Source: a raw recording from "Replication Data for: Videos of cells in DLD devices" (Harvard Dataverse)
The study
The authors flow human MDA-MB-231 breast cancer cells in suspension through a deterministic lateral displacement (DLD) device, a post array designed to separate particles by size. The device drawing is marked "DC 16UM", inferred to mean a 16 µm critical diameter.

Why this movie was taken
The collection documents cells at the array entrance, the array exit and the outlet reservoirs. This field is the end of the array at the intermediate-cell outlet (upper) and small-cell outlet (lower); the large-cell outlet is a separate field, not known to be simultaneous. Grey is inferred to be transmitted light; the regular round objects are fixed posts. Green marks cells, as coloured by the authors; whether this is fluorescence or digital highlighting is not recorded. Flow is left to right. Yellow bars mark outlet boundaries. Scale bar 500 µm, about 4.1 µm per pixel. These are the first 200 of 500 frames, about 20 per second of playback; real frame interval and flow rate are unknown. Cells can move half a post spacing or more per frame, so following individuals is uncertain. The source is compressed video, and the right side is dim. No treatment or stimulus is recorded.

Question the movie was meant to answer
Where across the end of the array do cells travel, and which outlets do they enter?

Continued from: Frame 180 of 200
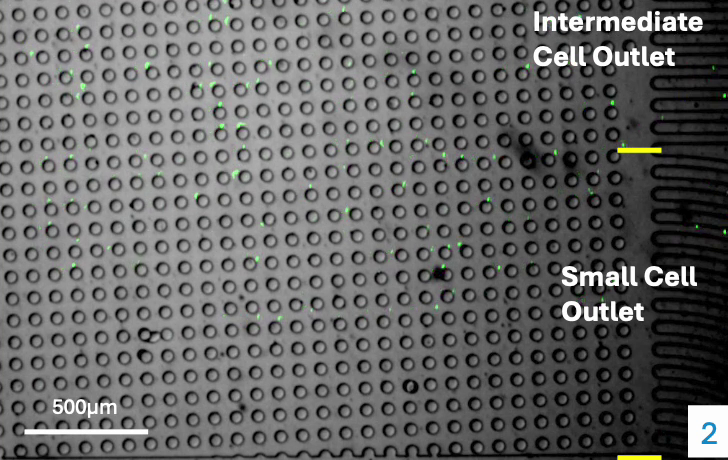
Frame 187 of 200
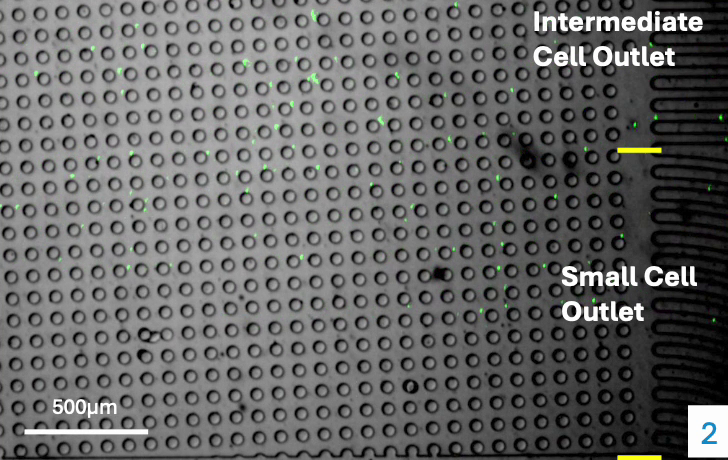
Flow beyond the last posts is fanning in both directions, so the gap also lowers some small-cell exits. One cell leaves near the middle of the small-cell side around frame 183, then falls by about one post row as it enters a channel by frame 187. Cells just above the boundary rise instead, and one reaches an intermediate channel mouth. Three cells leave together in the lanes just below the boundary at frames 182–183: the uppermost rises past it and probably enters the lowest intermediate channel, while the others go into the upper small-cell channels.

Inside the array, a compact bright patch stays together for about six posts. It seems to climb only about half as much as the rows here, but the shortfall is smaller than its bobbing around posts, and since entering near frame 168 it has kept to one lane between post rows. It is therefore still being bumped, as a doublet or one large cell would be. Two slower cells cover about three posts near the row tilt.

Farther upstream, a fast patch probably catches a slower cell, forming a larger cluster by frame 187; earlier encounters suggest this may be temporary. The bottom strip stays empty.

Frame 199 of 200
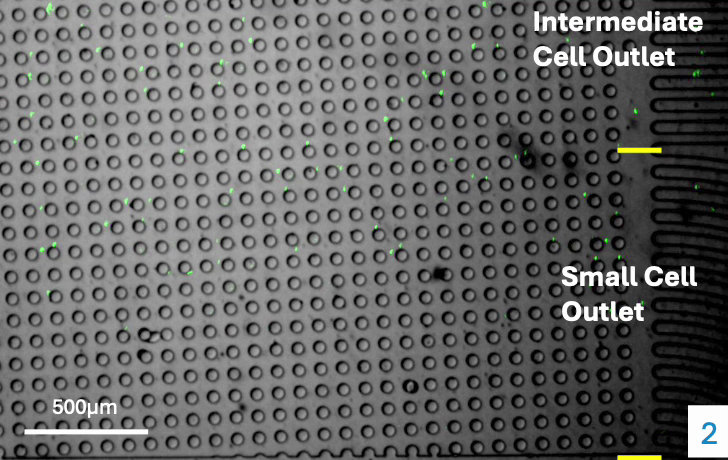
The array is delivering a tight group to the intermediate outlet, with the gap flow finishing the job. The compact bright patch followed earlier crosses its last ten or so posts still together, climbing in its lane, and remains two-lobed through the gap. Having probably held together across the whole field since about frame 168, it is the best candidate here for a true doublet. Two cells just below it overlap near frame 195, then open to about one post apart. Past the posts, the patch and the leading cell rise steeply and probably lie in intermediate channels by frame 199, while the last cell is in the gap above the boundary.

The outlet divide shows clearly in two cells leaving a row apart below the boundary at frames 193–194. The upper one rises past the boundary and probably enters the lowest intermediate channel by frame 197, while the lower one goes into a small-cell channel.

Behind the group, a rear cell travels nearly twice as fast as its neighbour, closing about two post spacings to half. Both climb similarly, again separating speed from displacement.

On the small-cell side, several cells reach the last posts below the boundary. New cells keep entering upstream, yet the bottom strip stays empty, so the sorted distribution has persisted throughout this record.

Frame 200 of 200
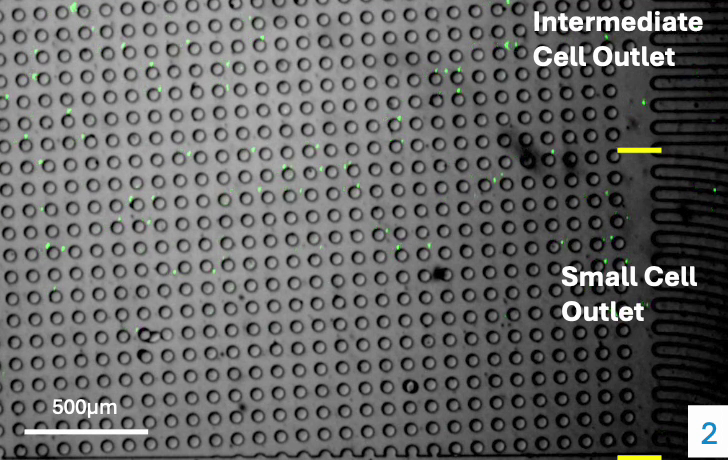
The posts are letting cells pass at uneven speeds, so groups open and close even in one frame. A two-lobed patch high in the array resolves into two cells about half a post apart, so it was probably not a bound doublet. In a pair lower down, the leader jumps over one post while its partner beside a post covers about a third, widening their gap to nearly one and a half. Another pair above them closes up, as expected if slow fluid beside posts and fast fluid in gaps take turns.

Beyond the last posts, the cell above the boundary rises about as far as it advances, while one leaving the small-cell side dips slightly, again fitting flow that fans both ways.

Overall, this record shows both outlets in use, with the small-cell side fed mainly through its upper part. Without cell sizes or views of the large-cell outlet, it cannot show how cleanly size set those routes.

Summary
Suspended MDA-MB-231 cells, rounded and carried by flow, crossed the end of a post array whose rows climb downstream. In DLD generally, larger cells are bumped along the rows while smaller ones zigzag with the streamlines (PMC11506467); softer cells may behave as smaller ones. From frame 1 to frame 200 (about 10 s of playback; real time unknown), cells kept mainly to the upper and middle array and left the bottom quarter almost empty. Supply came in batches and was about a fifth heavier around frames 150–180.

Cells travelled in lanes between the rows, bobbing around each post. Of 295 tracks longer than about seven posts, roughly five in six climbed at three quarters of the row tilt or more. In the lowest occupied lanes the typical climb was only about half the tilt, with sudden drops around a post, as zigzag steps would give. Speed varied several-fold but barely predicted climb. Most touching groups reopened within a few frames (150–154, 178–180). A few cells paused on posts for five to eight frames, and those followed afterwards moved on. Beyond the last posts, flow fanned outward, raising cells near the boundary (160–175) and lowering exits farther down the small-cell side (183–187).

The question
Largely answered for this field. Cells travel through the upper and middle parts of the array end and enter both outlets. Of 204 cells tracked near the end of the array, about two thirds (130) were in lanes that lead to the intermediate outlet and the rest in lanes leading to the small-cell outlet, where they used only its upper part. These counts miss some faint and fast cells. The effective divide lies about one lane below the drawn boundary: cells in the first lane below it rose in the gap and entered the lowest intermediate channel (47–49, 162–165, 172–175, 193–197), and no cell was counted in the uppermost small-cell channel.

The movie does not show how well size set the route, because cell diameters are not resolved and the large-cell outlet was filmed separately. In that separate field, cells were fewer and their marks somewhat larger and brighter, which fits size sorting, but the recordings may not match in time or exposure.

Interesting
1. *The lowest lanes behave differently.* Upper and middle cells keep one lane for up to 25 posts, while some of the lowest, fainter cells climb only about a third of the tilt over some 20 posts (81–128, 117–166). They may be smaller or softer, or the flow near the bottom wall may differ. Confidence is moderate. Test: high-speed tracking with per-cell diameter, comparing stiffened cells, softened cells and rigid beads in the same lanes.

2. *Contacts are mostly brief, with one likely exception.* Groups opened at frames 154 and 179, and a divider parted two touching cells at 176, so cells are probably catching up in slow fluid. One two-lobed patch probably held together across the whole field (168–197), in its lane throughout, as a bumped doublet or large cell would. I am fairly confident of the brief cases, less of the doublet. Test: mix two differently labelled populations and measure contact times with and without calcium chelation, which weakens cadherin adhesion.

3. *The gap after the posts shifts the cutoff.* Lanes down to about two rows below the boundary rise, and those from about four rows down fall. Unequal flow into the two sets of channels could do this. Confidence in the shift is high, in its cause low. Test: trace the gap with dye or small beads while changing the outlet resistances.

